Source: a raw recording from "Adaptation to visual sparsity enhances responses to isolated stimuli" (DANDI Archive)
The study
The authors ask whether neurons of the Drosophila motion-vision pathways adapt to stimulus sparsity, that is, whether contrast changes are rare and isolated or dense. They image genetically targeted neurons of the ON (brightening) and OFF (darkening) pathways by two-photon microscopy while head-fixed flies view light and dark patterns.

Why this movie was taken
It is one recording of many, not chosen for what it shows. L5 lamina neurons (ON pathway) express GCaMP6f (brighter = more calcium) in a living female, 2-7 days old (w+; UAS-GC6f/R21A05-AD; R31H09-DBD/+). One optic-lobe plane. Top: fluorescence. Bottom: change from each pixel's median in the clip (grey none, white brighter, black dimmer). First minute of 15 min; 4 raw frames averaged per frame, about 0.31 s apart at the stated 13 frames/s (the file also carries a conflicting rate of 3). Stimuli and their times are not recorded; scale unknown; the picture may be rotated or mirrored. Background subtracted, smoothed; large alignment jumps undone in 48 raw frames; bleaching uncorrected. Speckle is photon noise; paired black and white edges may be motion, faint stripes stray stimulus light.

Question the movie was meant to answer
Does calcium in L5 neurons change during visual stimulation, and if so where, when and in which direction?

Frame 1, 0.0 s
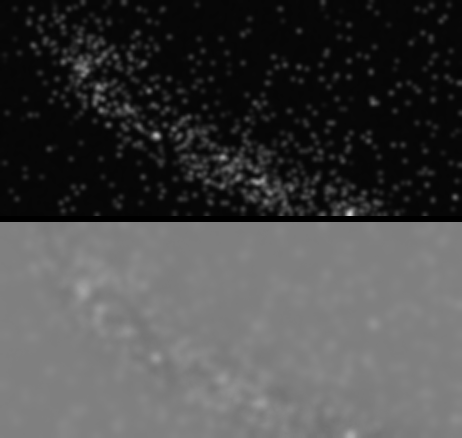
L5 neurons are lamina monopolar cells, one in each visual column, that send an axon into the medulla and form terminals in layers M1, M2 and M5. From other work, photoreceptors release histamine when light brightens and so inhibit L1. L1's glutamate output falls, which relieves inhibition of its targets; L5 receives strong L1 input, and brightening generally raises calcium in its terminals. L5 signals largely with graded voltage, so GCaMP6f reports the calcium that follows depolarization, smoothed over a few tenths of a second. Because columns map visual space, a local stimulus should raise calcium in a few neighbouring terminals, whereas a full-field one should engage the whole row. The experiment asks whether such responses depend on how sparse contrast changes are.

At the start, the L5 processes are only dimly fluorescent, forming an oblique, interrupted band, probably terminals of many columns within a medulla layer. Calcium appears near its clip median: only faint patches along the band sit slightly above it, with a few brighter spots. Photon counts are so low that these spots could be noise, and one frame cannot tell a raised baseline or less bleached indicator from a response. No column is yet clearly active.

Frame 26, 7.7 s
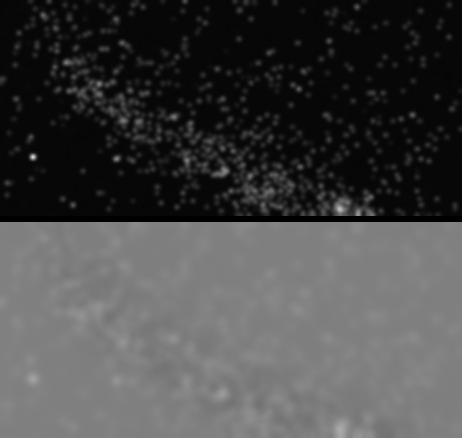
L5 terminals respond twice along the whole row, at 4.3–4.6 s and again at 6.5 s, probably because two bright flashes depolarize many columns together through disinhibition from L1. Their GCaMP6f signal reaches about three times its level of the first four seconds each time, with no consistent order along the row, and is largest in absolute terms at the lower end. A stimulus covering the receptive fields of all these columns would do this.

Unlabelled tissue also brightens and grows grainier for about 1 s in each episode, from about 4.0 and 6.2 s. Calcium in L5 cannot explain that; stray light from a bright screen probably reached the detector. It does not explain the row's signal either: within each episode the light stays on at a similar level while the terminals peak in the first 0.3–0.6 s and then lose roughly 40% of their signal. That makes the response transient, as expected if L5 reports the brightening more than the steady light.

Before 4 s the terminals only flicker with photon noise around a slightly raised level. By 5.8 s and 7.7 s they are back at or a little below that level. The small bright cluster left at the lower end at 7.7 s could be lingering calcium, but a similar spot was there at 0 s.

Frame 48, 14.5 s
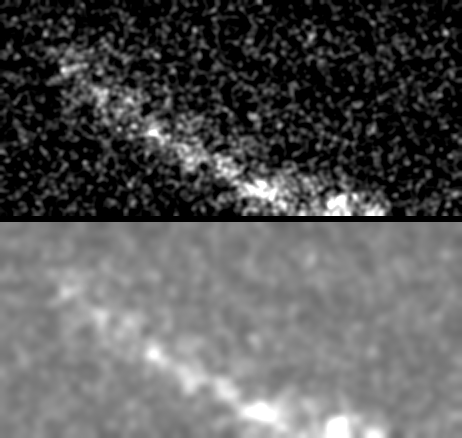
L5 terminals respond again and again in a regular train, with calcium rises shared along the row at about 8.5, 10.5, 12.5 and 14.5 s. Together with those at 4.3 and 6.5 s they are spaced almost exactly 2 s apart, so a periodic full-field flash is the likely drive, acting through L1 disinhibition. At 14.5 s the GCaMP6f signal is above median along the whole row, in discrete clumps that may be single terminals or small groups, and is the highest so far by about a fifth; the sampling moment within so brief a peak could account for part of that.

Unlabelled tissue brightens in step for about 1 s each time, which marks the flashes. Within each flash the terminals peak within a few tenths of a second and then lose much of their signal while the light is still on, so neither stray light nor a detection floor explains the response. In each dark gap the row returns to near or slightly below its clip median.

The peaks do not shrink over these six flashes, so this train gives no sign of adaptation building up from one flash to the next. The tissue is displaced a little between about 8 and 11 s, yet the rhythm continues through it. The stronger lower end may reflect visual position, indicator level or how the plane cuts the layer.

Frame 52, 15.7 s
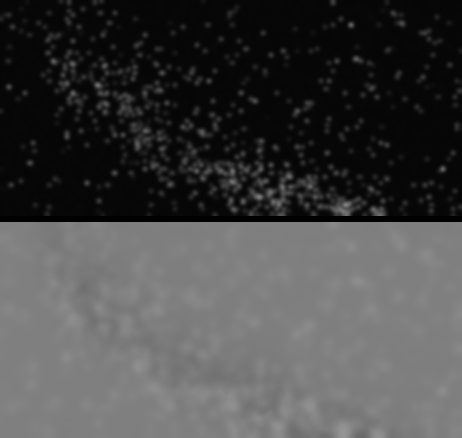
L5 terminals are losing calcium along the whole row, probably because a depolarization shared by many columns has ended or decayed. Their GCaMP6f signal drops steeply from 14.5 to 15.1 s, is only slightly above median at 15.4 s, and is about at median by 15.7 s. That pace suits calcium clearance plus GCaMP6f decay.

Most of this fall comes while unlabelled tissue is still bright; that background drops abruptly only between 15.1 and 15.4 s, probably as stray stimulus light ends. The different timing strengthens the case that the 14.5 s rise included real calcium. If the stray light marks a bright screen, L5 responds transiently and relaxes before the light ends, but the stimulus is unrecorded. The clumps also blur and shift, so tissue movement may exaggerate the decline.

The faint below-median areas at 15.7 s lie beside brighter ones, which suggests displacement, so they do not establish a calcium undershoot after light-off.

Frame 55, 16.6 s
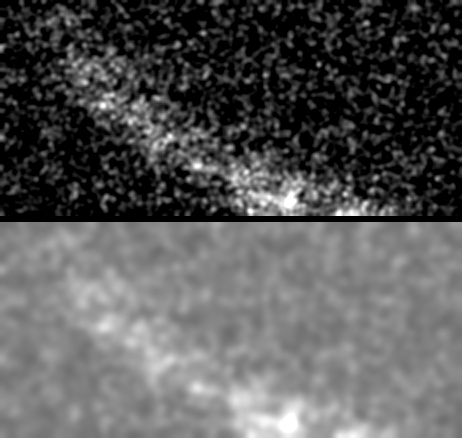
L5 terminals are gaining calcium again along the whole row, on schedule for the next flash of the 2 s train, so a new brightening has probably depolarized many columns together. At 16.0 s their GCaMP6f signal is slightly below median. Unlabelled tissue brightens almost fully by 16.3 s, probably from stray stimulus light, when the row has made about half of its rise. By 16.6 s that background has hardly changed, yet the terminals are much brighter, in clumps and most strongly toward the lower end. Added light alone should lift both at once, so a rise that continues after the light step supports real calcium entry. A lag of a few tenths of a second fits L1 disinhibition followed by calcium build-up and GCaMP6f's rise time, although each frame averages about 0.3 s.

The low signal at 16.0 s resembles that at the end of the earlier dark gaps and lies somewhat below the level before the first flash. A small calcium dip in darkness after each flash is therefore plausible, as L1 resumes releasing glutamate; decay of a raised starting level would look similar.

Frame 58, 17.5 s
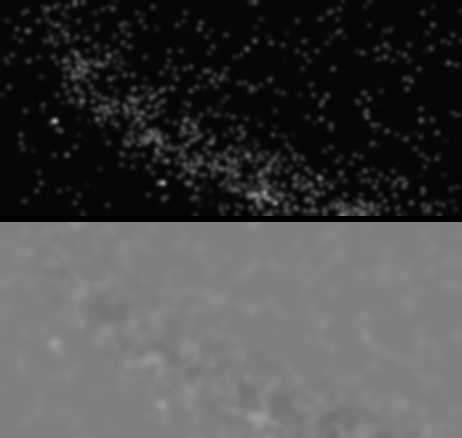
L5 terminals have lost the calcium gained at 16.6 s, completing the seventh rise and fall of the regular train, each shared along the row and transient within its flash. Their GCaMP6f signal is already clearly weaker at 16.9 s, including at the lower end, although unlabelled tissue is about as bright as before. Stray light then fades partly at 17.2 s and is gone by 17.5 s, when the row is near its median. As at 14.5–15.1 s, calcium starts falling before the light ends, so light-off alone cannot explain the decline. From other work, L5 responds transiently to light steps, and a circuit model reproduces this with a hyperpolarization-activated H-current in L1, L2 and L5 [PMC12672718]; GABAergic C2 and C3 feedback cells also contact L5 [PMC13211874]. Either could make depolarization wane here, with calcium clearance and GCaMP6f decay setting the pace.

The row is also narrower at 16.9 s and slightly displaced by 17.5 s, but the same early fall recurs in every flash, so tissue movement is at most a minor contributor. The below-median areas at 17.5 s are patchy and lie beside brighter ones, so they establish no dip at that moment.

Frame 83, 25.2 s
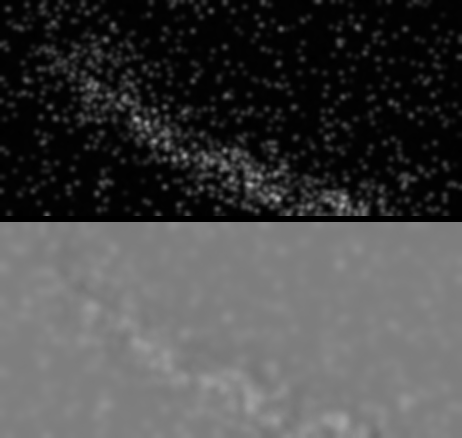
L5 terminals stop responding when the flash train ends and settle into a low-calcium state for about five seconds. No rise comes at about 18.5 s, when the 2 s rhythm would have brought one, and unlabelled tissue stays dark. Their GCaMP6f signal falls below median along most of the row by 18.8 s and holds at about half the level reached in the earlier dark gaps until about 23.5 s, changing little in between. Sustained dimness could let L1 depolarize, release more glutamate and keep L5 inhibited; alternatively calcium simply reaches rest once flashes cease.

At 20.0 and 21.5 s the dip is continuous, without matching bright edges, so sideways displacement alone explains it poorly. The tissue does shift around 18.5 s and again near 21–23 s, and the row looks diffuse, but a second L5 fly from the same study goes low over the same seconds, which a chance focus change would not do.

Recovery begins at about 24 s, when the row is near median, and reaches moderately above it by 25.2 s. Unlabelled tissue brightens slowly over the same period, from about 24 s, much more faintly than in the flashes. A gradual increase in light is therefore the likely drive, reaching L5 as slowly relaxing inhibition rather than a sharp step.

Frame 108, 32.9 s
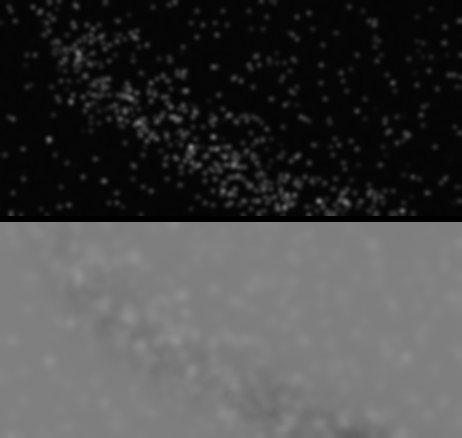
L5 terminals undergo a strong calcium transient that travels along the row, then fall to a low level that outlasts it. A small rise shared along the row peaks at about 25.5 s and fades to near median by 26.5 s. The large one then starts at the upper end, which peaks at 27.4 s, reaches the middle columns at 27.7 s and the lower end at 28.0 s. The earlier flashes lifted all columns at once; because columns map visual space, this sequence over roughly half a second suggests a bright edge or bar sweeping across their receptive fields, each column being disinhibited through L1 as it passes.

By 28.9 s the GCaMP6f signal is only modestly above median, although unlabelled tissue is still about as bright as at the peak, so stray light cannot account for the fall. A second L5 fly peaks at the same moment, with a weaker sequence along its own row, which argues for the stimulus rather than focus or tissue movement.

By 30.2–30.5 s the row is below median, most clearly at its lower end, and stays low and patchy to 32.9 s, with only slight recovery. At 30.5 s the background resembles that at 26.5 s, yet the terminals are dimmer, so losing stray light is not the whole explanation. L1 inhibition in dimness, an after-response or a return to rest could each produce it.

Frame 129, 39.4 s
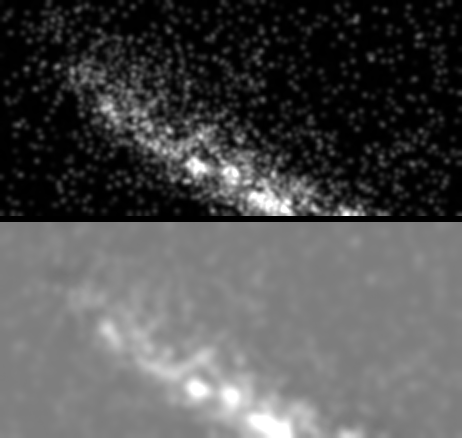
L5 terminals stay in their low-calcium state until about 36 s, then rise in two stages. Their GCaMP6f signal is below median along much of the row at 33.8 and 35.1 s, so the hint of recovery at 32.9 s did not last. It recovers slightly, to near median, at 36.3–37.2 s, while unlabelled tissue begins to brighten slowly. At 37.5–37.8 s it jumps in the whole row within about half a second, then holds at a raised shoulder until 39.1 s, highest toward the lower end.

A second, larger rise then begins at the lower end, whose columns peak at 38.8–39.1 s, and reaches the middle columns by 39.4 s. At that time the upper end is still climbing. This order is the reverse of the one at 27.4–28.0 s, so a bright edge or bar probably crosses the columns in the opposite direction, relayed through L1. The shoulder before it may mark an earlier, broader brightening; the stimulus itself is unrecorded.

Unlabelled tissue changes little between 38.2 and 39.4 s while the middle terminals brighten further, so stray light cannot explain that last gain. Two rounded hot spots, probably individual terminals, and a fine oblique process emerge by 39.4 s. They fit the moving front reaching those columns, though a small focus shift could also help reveal them.

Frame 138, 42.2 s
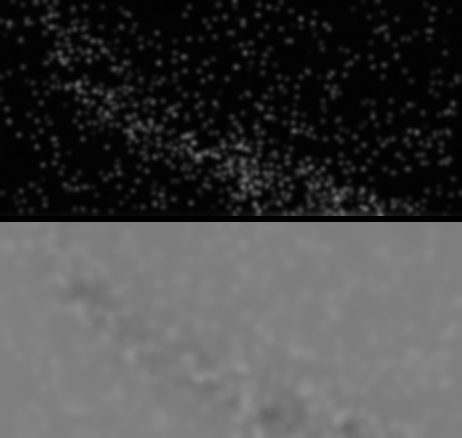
L5 terminals complete a calcium wave that ends at the upper end of the row, then lose most of their raised calcium by 42.2 s. The upper columns peak at 39.7 s, just as those at the lower end fade, so the wave begun at the lower end at 38.8 s has crossed the visible row in about 0.9 s. The disappearance of the two hot spots by 40.0 s fits columns responding one after another better than different terminals entering the plane. A bright border moving over neighbouring receptive fields would drive L1, and through it L5, in this order.

The GCaMP6f signal as a whole falls steeply to 40.6 s, then makes a small second rise at 40.9 s shared along the row, before declining to near median at 41.8 s. Unlabelled tissue stays fairly bright through the steep phase and again at 40.9 s, and dims clearly only at 41.8–42.2 s, so light loss cannot explain the first fall. Waning input from L1 or inhibitory feedback could end each column's peak, while the small second rise may follow another brightening.

At 42.2 s patches at both ends fall slightly below median as the background darkens, and the tissue shifts at the same time. This could begin another low state, but it is not yet continuous.

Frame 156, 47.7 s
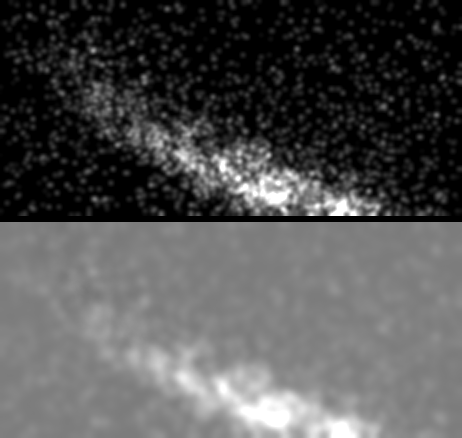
L5 terminals pass through another low-calcium period and then make two strong calcium rises, the first nearly simultaneous along the row and the second starting at its lower end. The faint dip at 42.2 s did develop: GCaMP6f signal is low along much of the row from 42.8 to 45.5 s, while unlabelled tissue becomes darker. That fits L1 releasing more glutamate onto L5 in dimness, or rest, although clumps displaced beside the dark strip at 44.0 s show that movement contributes.

The first rise is under way at 45.8 s, although the background is no brighter than at 42.2 s, so stray light cannot explain it. Calcium peaks in all columns at about 46.2–46.8 s, most strongly toward the lower end, and has fallen by a third by 47.1 s, before the background dims at all. It then climbs again to a higher peak at 47.7 s, reached by the lower half of the row while the upper end is still low.

A brightening seen by many columns together, followed by a bright edge or bar entering the field of the lower columns, would produce this pair through L1 disinhibition. The lag of the upper end repeats the order seen at 38.8–39.7 s, so different column timing is now more likely than different terminals entering focus.

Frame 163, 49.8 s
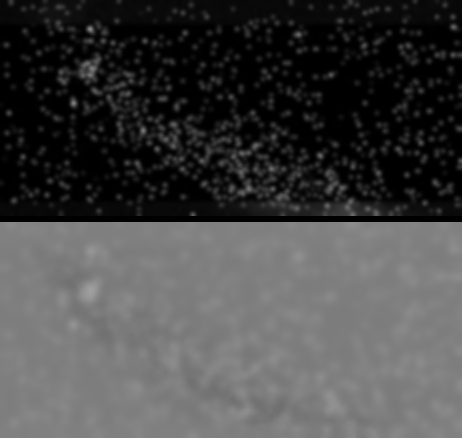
L5 terminals finish a calcium wave that runs to the upper end of the row, then lose nearly all of it within about 1.5 s. The upper columns brighten and peak at 48.0 s just as the lower end fades, about a third of a second after the lower columns peaked. This is the same direction as at 38.8–39.7 s, and it suggests that a bright edge or bar crossed the columns' receptive fields from those of the lower end toward those of the upper end. The row shifts little during the crossing.

Their GCaMP6f signal then falls steeply through 48.3 s, is weakly above median at 48.6 s and patchily near it by 49.2 s, a pace set plausibly by calcium clearance plus indicator decay. Unlabelled tissue is brightest at 48.0–48.3 s and dims only gradually, being still clearly raised at 48.6 s, so, as in earlier episodes, most of the fall precedes loss of stray light. Waning depolarization through L1 input or inhibitory feedback remains the likely cause.

By 49.8 s the row is near median, with only thin, patchy dark areas and one small raised spot at the upper end. Tissue displacement was corrected in that frame, so neither a new dip nor a local response is established.

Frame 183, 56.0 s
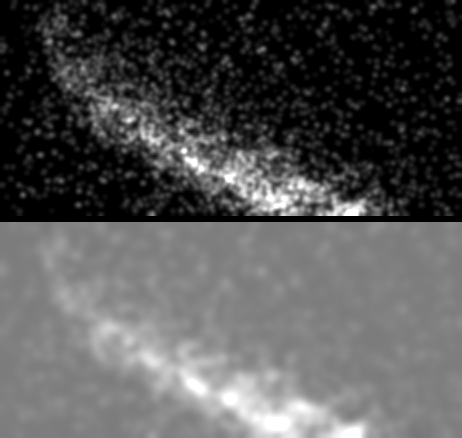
L5 terminals spend nearly three seconds in another low-calcium state, then rise to a shared shoulder followed by a sharp wave. The dip left open at 49.8 s does develop: GCaMP6f signal is below median as a near-continuous strip from 50.2 to 52.9 s as unlabelled tissue darkens, again fitting L1 inhibition of L5 in dimness, or rest.

At 53.2–53.5 s calcium rises steeply in the whole row. It holds near that level to 54.5 s, then declines to little more than half by 55.4 s, the lower end holding longest. Unlabelled tissue brightens through this decline, so loss of stray light cannot explain it; waning depolarization could. The decline is gradual over more than a second, which makes a brief focus shift an unlikely cause.

The terminals then reach their highest calcium of the minute, in sequence. The upper columns peak at 55.7 s while the lower end is still low, and the middle and lower parts are bright at 56.0 s. This is the order seen at 27.4–28.0 s, opposite to that at 38.8–39.7 and 47.7–48.0 s. A broad brightening followed by a bright edge or bar moving across the columns would fit, each column being disinhibited through L1 in turn.

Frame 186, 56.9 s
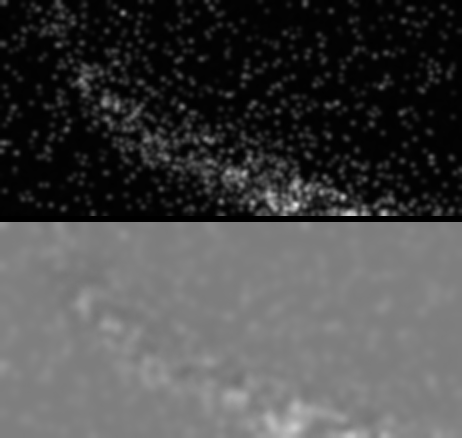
L5 terminals complete a calcium wave that leaves the row at its lower end, losing most of the response within about a second. The upper columns, which peaked first, are already fading by 56.0–56.3 s, the middle columns follow, and the lowest columns peak only at about 56.3 s. By 56.6 s only two clumps at the lower end, probably terminals or small groups, stay strongly raised; by 56.9 s these have faded too, leaving the lower end modestly above median and the rest near it. The lower end therefore fades last mainly because it was activated last, about half a second after the upper end, as expected if a bright edge or bar crossed the columns' receptive fields in that order.

Unlabelled tissue dims only slowly over this second, so lost stray light cannot explain most of the fall. As before, waning L1-driven depolarization or inhibitory feedback probably ends calcium entry in each column, followed by clearance and indicator decay.

The upper row also shifts and changes shape, so movement may alter individual clumps, but it need not be invoked for the order. No new dip has yet appeared.

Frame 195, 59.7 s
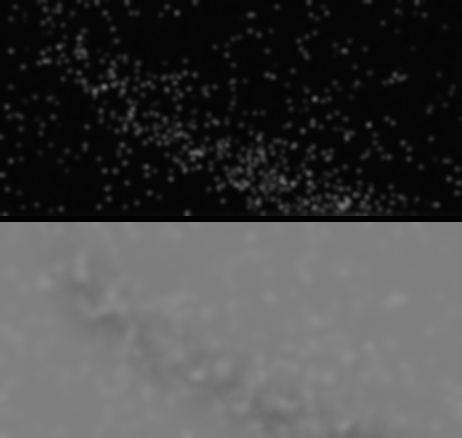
L5 terminals finish losing their calcium and enter another low state, again after the light seems to go off. At 57.2 s most of the row is near median while the lower end keeps a raised clump. Unlabelled tissue darkens by 57.8 s, when only a small spot there remains raised. From 58.5 to 59.1 s GCaMP6f signal is below median as a near-continuous strip, so the dip follows darkening, as it did near 50 s. More glutamate from L1 in dimness could hold L5 down.

By 59.7 s the strip is patchier, with clumps displaced beside it, so partial recovery and tissue movement are not separable.

One caution on the low states: the clip median includes active periods, so a low state may be a return to rest rather than inhibition below it. This low is close to the level of those near 20, 44 and 52 s, as a common resting or inhibited level would be. Over the minute, L5 calcium first rises in unison with regular flashes and later in waves that cross the row in either direction. The stray light shows that brightening accompanies the rises, but without the stimulus record its pattern remains inferred and adaptation to sparsity cannot be tested.

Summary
L5 neurons, one per visual column, carry ON-pathway signals into the medulla. From other work, brightening hyperpolarizes L1, cuts its glutamate release and disinhibits L5, whose terminals then gain calcium. Here the terminals form an oblique row with two kinds of response. From 4.3 to 16.6 s their GCaMP6f signal rises seven times, 2 s apart and all along the row together, each time with about 1 s of stray light; full-field flashes are the likely drive. Each rise peaks within a few tenths of a second and fades while the light stays on. After about six seconds near the floor, larger transients come at 27.7, 39.4, 47.7 and 56.0 s and travel along the row in about 0.5–0.9 s: from upper to lower end at 27.7 and 56.0 s, the reverse at 39.4 and 47.7 s. Rises shared along the row precede them, a small one at 25.5 s and larger ones at about 38, 46.5 and 53.5 s. Between episodes the row sinks to a similar low level, around 18.8–23.5, 30–36, 42.8–45.5, 50.2–52.9 and 58.5–59.7 s, usually while unlabelled tissue is dark. L1 inhibition in dimness could cause these lows, but they may simply be rest.

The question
Yes, calcium in L5 changes with the stimulus, as far as stray light reveals it. It rises along the whole visible row, most in absolute terms toward the lower end, and falls back to or below its clip median. The strongest evidence is timing: seven rises locked to seven light steps, with the fall beginning while the light is still on. A second L5 fly from the same study shows the same train and later peaks within about a second of these, so focus change or tissue movement cannot be the main cause, though they distort individual clumps. Rises accompany brightening, as an ON response should, but contrast polarity, exact latency and stimulus shape are inferred, not recorded. The flash peaks do not shrink from first to seventh. Whether L5 adapts to stimulus sparsity cannot be established from this minute.

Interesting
1. L5 calcium falls before the stray light does in every flash. L5 therefore seems to signal change more than sustained brightness, and confidence is fairly high. From other work L5 is transient, and a circuit model needs an H-current in L1, L2 and L5 to reproduce this [PMC12672718]; C2 and C3 feedback onto L5 [PMC13211874] is another candidate. Light steps of varied length, with HCN channels or C2/C3 silenced, would separate them.

2. The later transients cross the row in alternating order. Columns map visual space, so a bright edge or bar moving in opposite directions is the simplest reading. Confidence is moderate: the order is clear here and absent in the flashes, but weaker in the second fly. Bars of known direction and speed, with mapped receptive fields, would test it, and would show whether L5 responds equally to both directions.

3. The wave peaks exceed the flash responses in most cases, although much less stray light accompanies them. A local moving border may drive L5 more than a uniform flash because wide-field flashes also recruit surround inhibition, or because a long dim period came first. Confidence is low. Flashes and edges matched for contrast and for the preceding dark interval would separate these.

